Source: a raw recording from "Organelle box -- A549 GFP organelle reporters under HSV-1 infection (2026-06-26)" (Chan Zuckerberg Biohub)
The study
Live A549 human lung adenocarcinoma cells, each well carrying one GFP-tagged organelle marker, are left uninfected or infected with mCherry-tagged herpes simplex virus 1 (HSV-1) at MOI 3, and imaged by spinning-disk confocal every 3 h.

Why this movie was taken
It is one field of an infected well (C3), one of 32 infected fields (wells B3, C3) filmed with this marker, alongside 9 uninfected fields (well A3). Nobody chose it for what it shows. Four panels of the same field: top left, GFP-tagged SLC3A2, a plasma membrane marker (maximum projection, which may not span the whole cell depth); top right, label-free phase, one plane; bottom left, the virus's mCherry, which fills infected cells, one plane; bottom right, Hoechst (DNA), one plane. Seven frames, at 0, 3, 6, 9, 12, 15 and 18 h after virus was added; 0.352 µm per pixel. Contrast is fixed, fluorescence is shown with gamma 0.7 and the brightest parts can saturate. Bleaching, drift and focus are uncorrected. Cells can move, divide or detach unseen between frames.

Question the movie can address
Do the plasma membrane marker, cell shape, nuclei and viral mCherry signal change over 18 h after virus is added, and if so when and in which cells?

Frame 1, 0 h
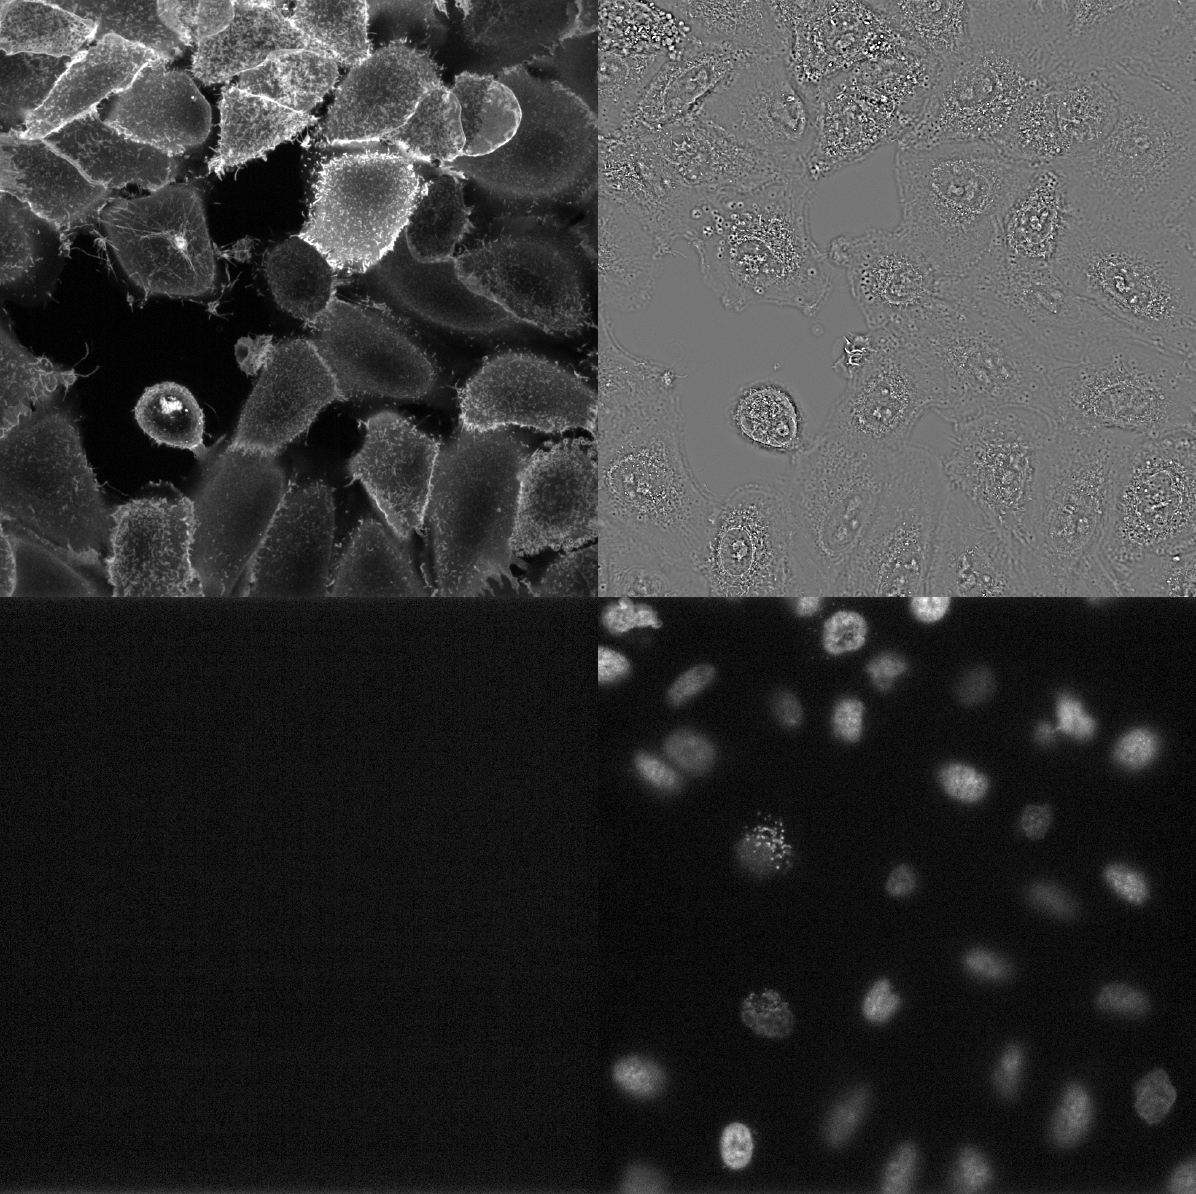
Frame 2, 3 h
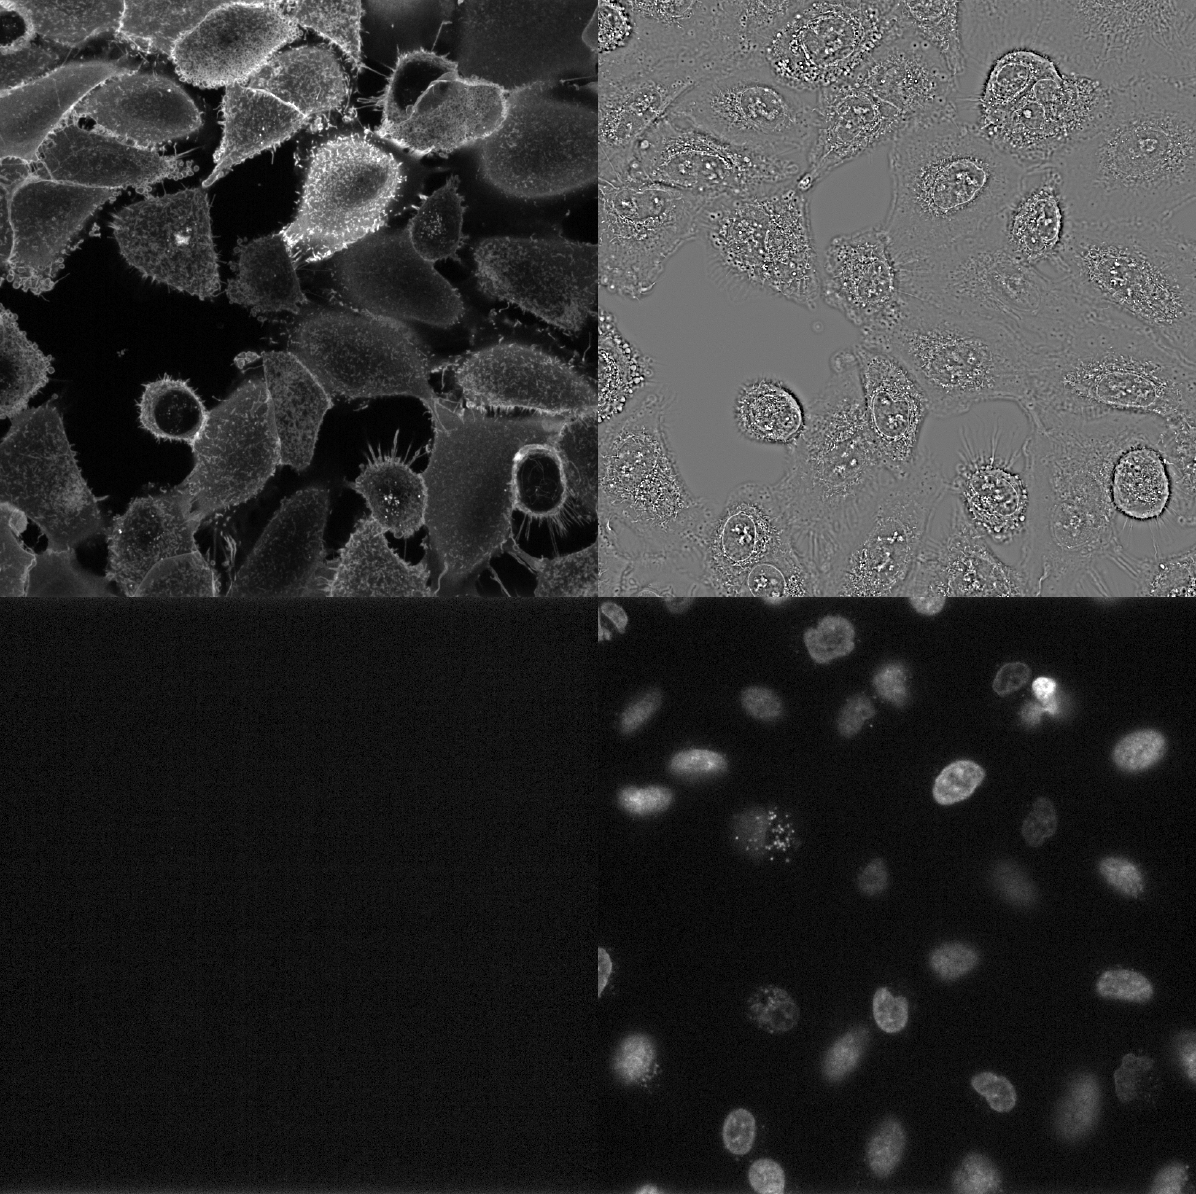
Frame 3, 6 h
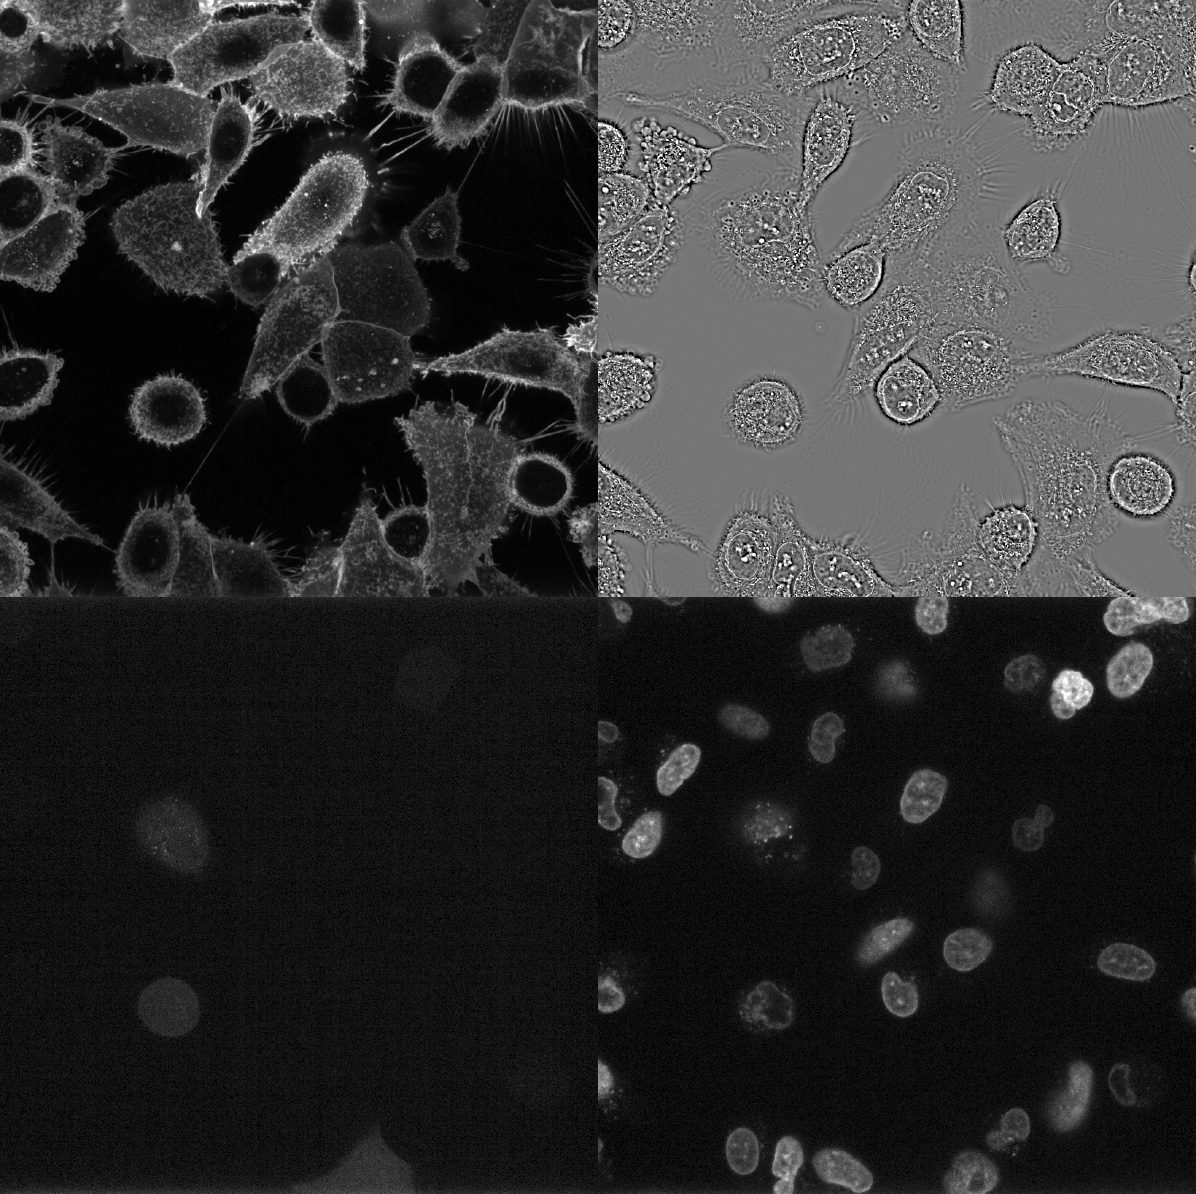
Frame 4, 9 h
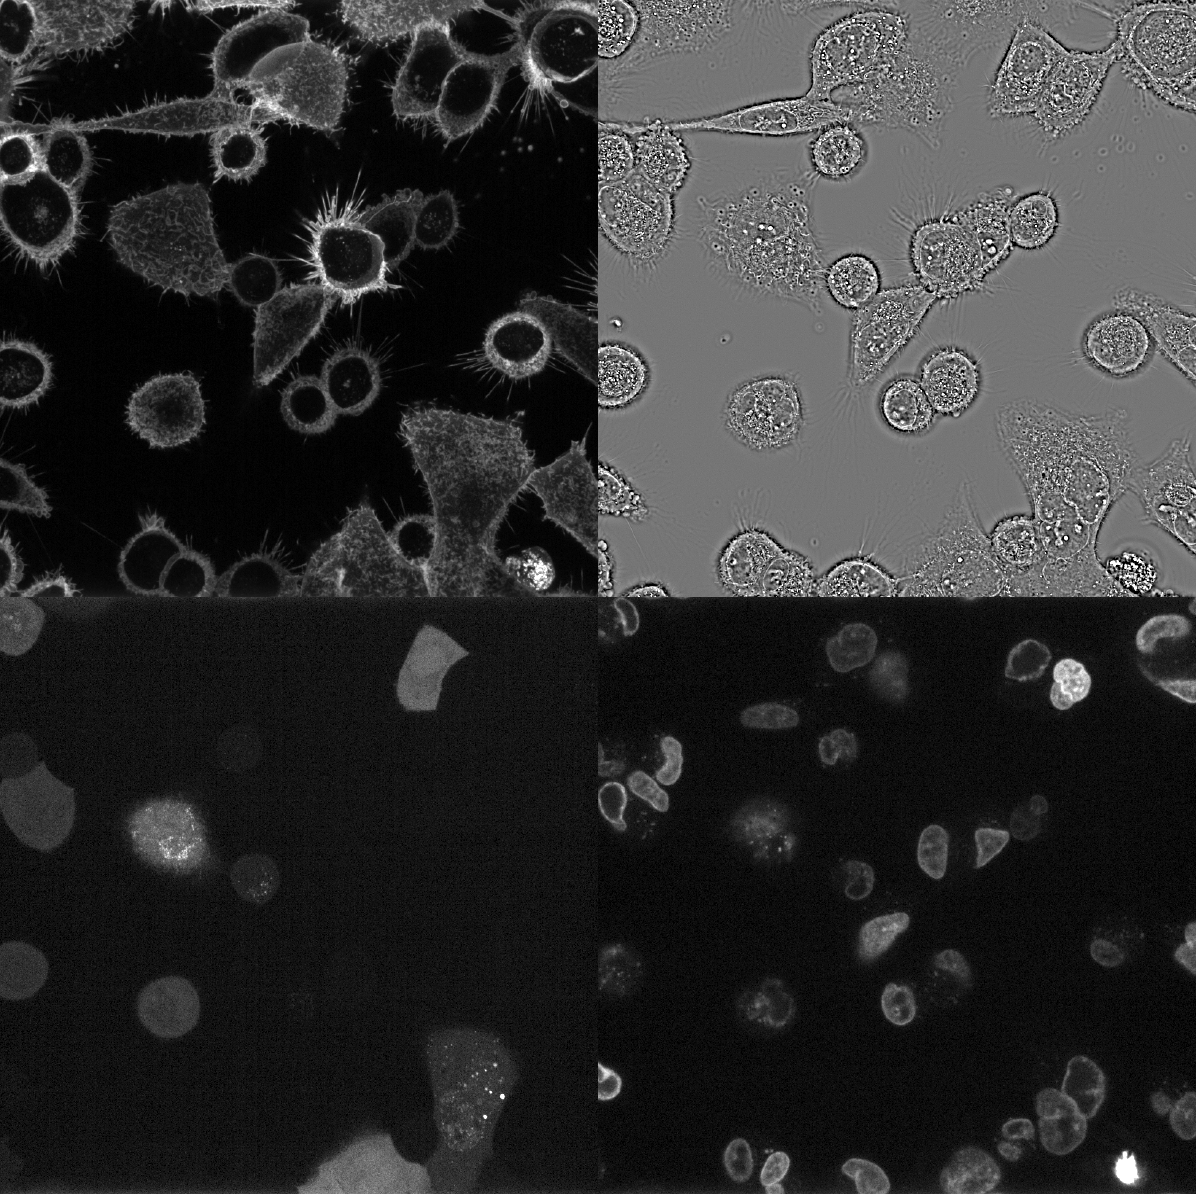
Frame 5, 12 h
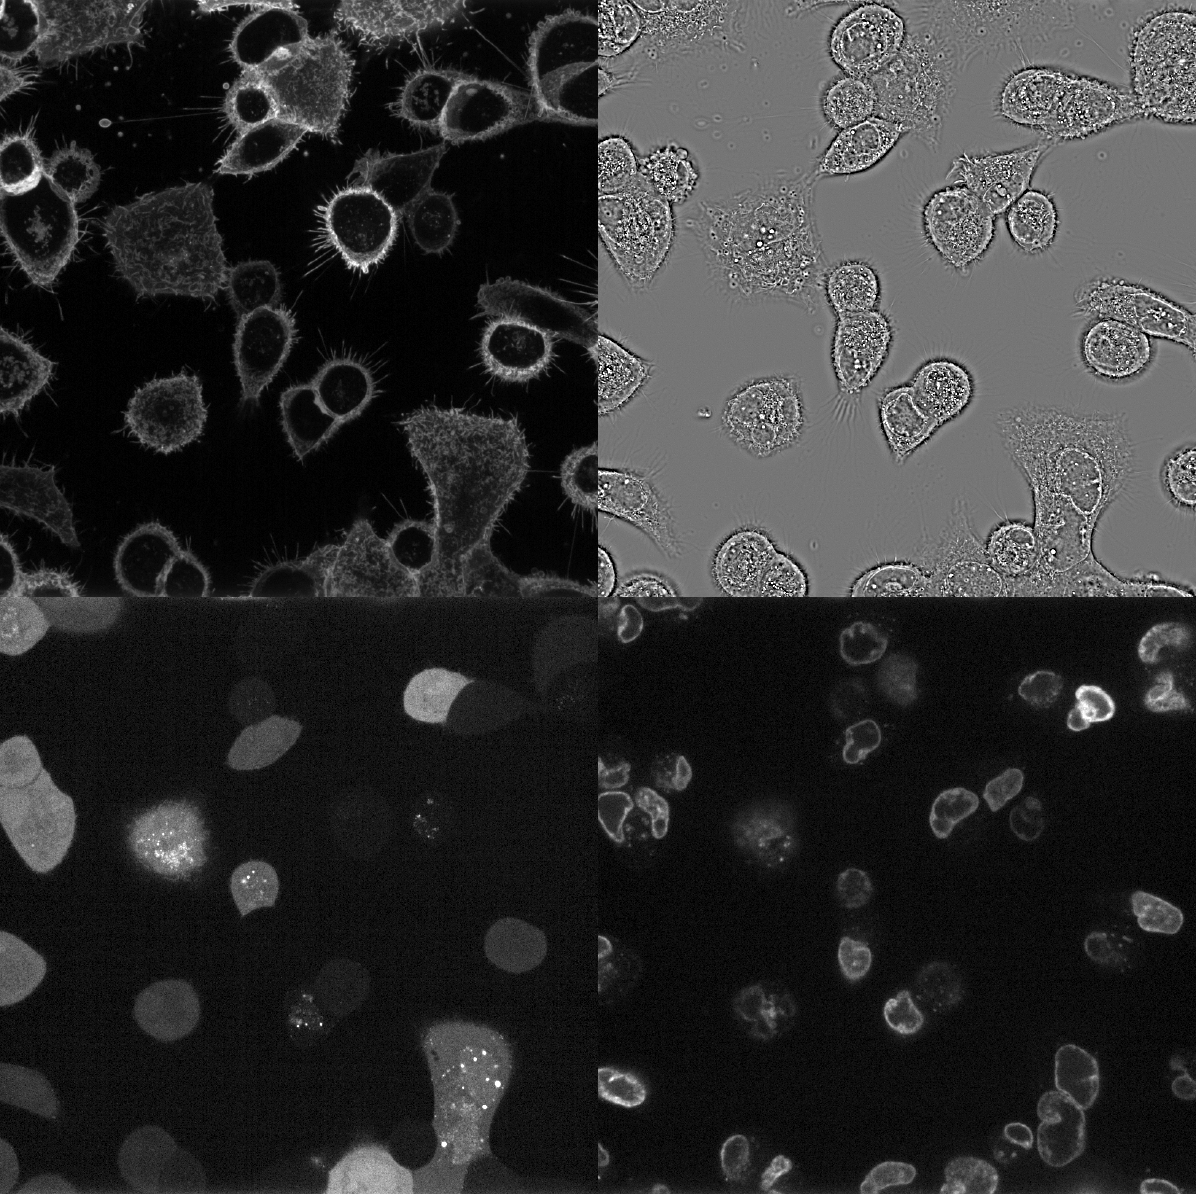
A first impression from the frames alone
Cells contract and separate hours before their own viral reporter becomes detectable. Frames show a few cells contracted at 3 h and widespread rounding with SLC3A2-coated retraction fibres at 6 h, when mCherry is clear in only about three cells. Several of these rounded cells become positive later, between 9 and 15 h. The notes report that uninfected fields filled in over the same period. Inference: an early viral product, a tegument protein or a signal from infected neighbours weakens adhesion before reporter accumulates. The order is the reverse of what reporter-based staging would assume. A slow or late-promoter reporter could explain much of the lag, and the controls sit in another well.

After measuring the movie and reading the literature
Infected cells often shrink before their reporter lights up
In four of four filmed fields of herpes-infected lung cells, half of the loss of cell cover came at 3-6 hours but half of the red viral reporter's spread only at 8-10 hours, so many cells contract before they look infected; what makes them contract was not tested.

The cause of the contraction could not be tested: these movies hold no immediate-early marker, no inactivated virus, no conditioned medium, and only one control well. What can be tested is order, and it holds at field level in 4 of 4 infected fields from two wells.

SLC3A2-GFP outlines an almost closed sheet at 0 h. By 6 h many cells have drawn in on membrane-coated retraction fibres, and by 9 h most stand apart. In the main field cover falls from 87.7 % to 64.5 % at 6 h and 46.5 % at 9 h, when reporter-positive area is 5.5 % and 17.7 % on its way to 47.4 %. Across the four fields half the loss is reached at 3.0-5.7 h and half the reporter area at 7.9-10.3 h. Both uninfected fields spread instead; their starting cover is close to that of two infected fields. The projection and GFP dimming cannot account for this, because single-plane phase cover falls as well. The single mCherry plane and its detection floor may stretch the lag.

Single cells support the order with limits. Of 15 cells followed by hand, mostly because they contract, 11 are contracted in a frame with reporter below threshold and positive later; only 6 of these show no hint of signal while contracted. One reporter-positive cell stays flat to 18 h, one was round at 0 h, and one rounds by 12 h and never turns positive. Reporter-negative cells pooled over four fields shrink from a median 704 to 380 µm² by 9 h, though in the main field they hardly change by 6 h.

Several measurements go against contraction being independent of infection. At 6 h small cells are not enriched for reporter-negative ones (16 of 28, against 39 of 64 overall), and positive cells are the smaller in 3 of 4 fields. Few cells are contracted at 3 h in the main field.

The likeliest reading is ordinary cytopathic effect in already infected cells, with reporter detected late: 71 of 74 scored cells are positive by 18 h. This is inference. Tegument, neighbour signals and handling remain possible. The nearest paper opened, PMC7948757, already places early shape change before its late mCherry and rounding as that appears; what is left is the size of the lag in this virus and cell line. In these four fields, reporter-negative cells at 6-9 h should not be taken as uninfected. The record reports none of this.

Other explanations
1. Incoming tegument or entry signalling without new viral expression (about 9 %). For: 31-50 % of cover loss by 3 h in three fields. Against: the main field, same virus, shows 4 % at 3 h. Test needed (inactivated virus) not available.
2. Signal from infected neighbours or the inoculum (about 8 %). For: cell n, contracted and negative to 18 h. Against: 71 of 74 scored cells become positive. Test needed (conditioned medium) not available.
3. Handling, medium or well effect (about 6 %). For: all controls are in one well and mock treatment is not described. Against: both infected wells contract and both control fields spread over the same hours.
4. Imaging or thresholding as the main cause (about 2 %). The single mCherry plane could miss reporter in flat cells, but rounded cells cross the plane as clear rings. The GFP projection may not span the cells, and GFP dims, which could shrink GFP cover; phase cover falls too. The detection floor does lengthen the apparent lag: 5 of 11 tracked cells have 0.004-0.007 while contracted.
5. Cell loss, density or mitosis. Against: scored nuclei 25 at 0 h, 22 at 9 h in the main field; C3_15 and B3_14 start at 57.3 and 63.7 % cover against 58.7 and 62.8 % in controls; rounded mitoses in controls are few and have condensed chromatin.

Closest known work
Nearest, PMC7948757 (opened, passages read): eYFP-ICP0/gC-mCherry HSV-1. Same: shape change staged against reporters; morphological change seems to start in stage 2, before gC-mCherry, and cells usually start to round in stage 3 as it appears. Differs: staging done in fibroblasts (HFF) from images at 3.5-9.5 h; no footprint-against-reporter curve in the passages read. Left as new: only the measured lag in A549 fields with SLC3A2 and this mCherry virus. 
PMC6249643 (opened, passages): HSV-1-GFP (CMV promoter) in HeLa, MOI 10; cytopathic effect from 8-10 h, later than here; order against GFP not given in the passages read. 
PMC10317221 (opened, passages): virus lacking VP22 makes all fibroblasts GFP-positive by 20 h without rounding, so reporter and rounding can uncouple; rounding there goes with late-protein translation, which speaks against a purely early trigger in that system. 
PMC10374626 (opened, passages): a smaller, rounder HeLa subpopulation had higher viral expression than one other at 12 h; fixed cells. 
PMC2882321 (opened; word search for rounding, no match; abstract: ICP0 dismantles microtubules). 
PMC6570482 (opened; word search found nothing relevant). 
PMC11496782 (opened): a different virus (JEV). 
PMC13431605 (abstract only): US3 remodels F-actin.

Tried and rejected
Phase-halo score for rounded cells: rejected as insensitive, since it called only 2 cells round at 9 h in the main movie where many rings are visible. Its counts, pooled: round and reporter-negative 5 of 5 at 3 h, 8 of 15 at 6 h, 6 of 15 at 9 h; uninfected 0-1 round per time point. 
Footprint watershed: excludes edge cells and can split or merge touching cells; 3 of 67 objects at 3 h were called reporter-positive and were very small (median 195 µm²). These may be real faint cells in which contraction and reporter appear together, which goes against a lag in every cell, or segmentation errors. The Spearman value at 9 h was not returned. 
Hand tracking: 3 h gaps make some identities uncertain (j, h and i most); cells were chosen, not sampled. 
Sensitivity: noise measured in uninfected movies by the same method; the same map detects faint cells at 6 h. 
Literature searches found no paper plotting cell footprint against reporter onset in A549; open-access titles and abstracts only.

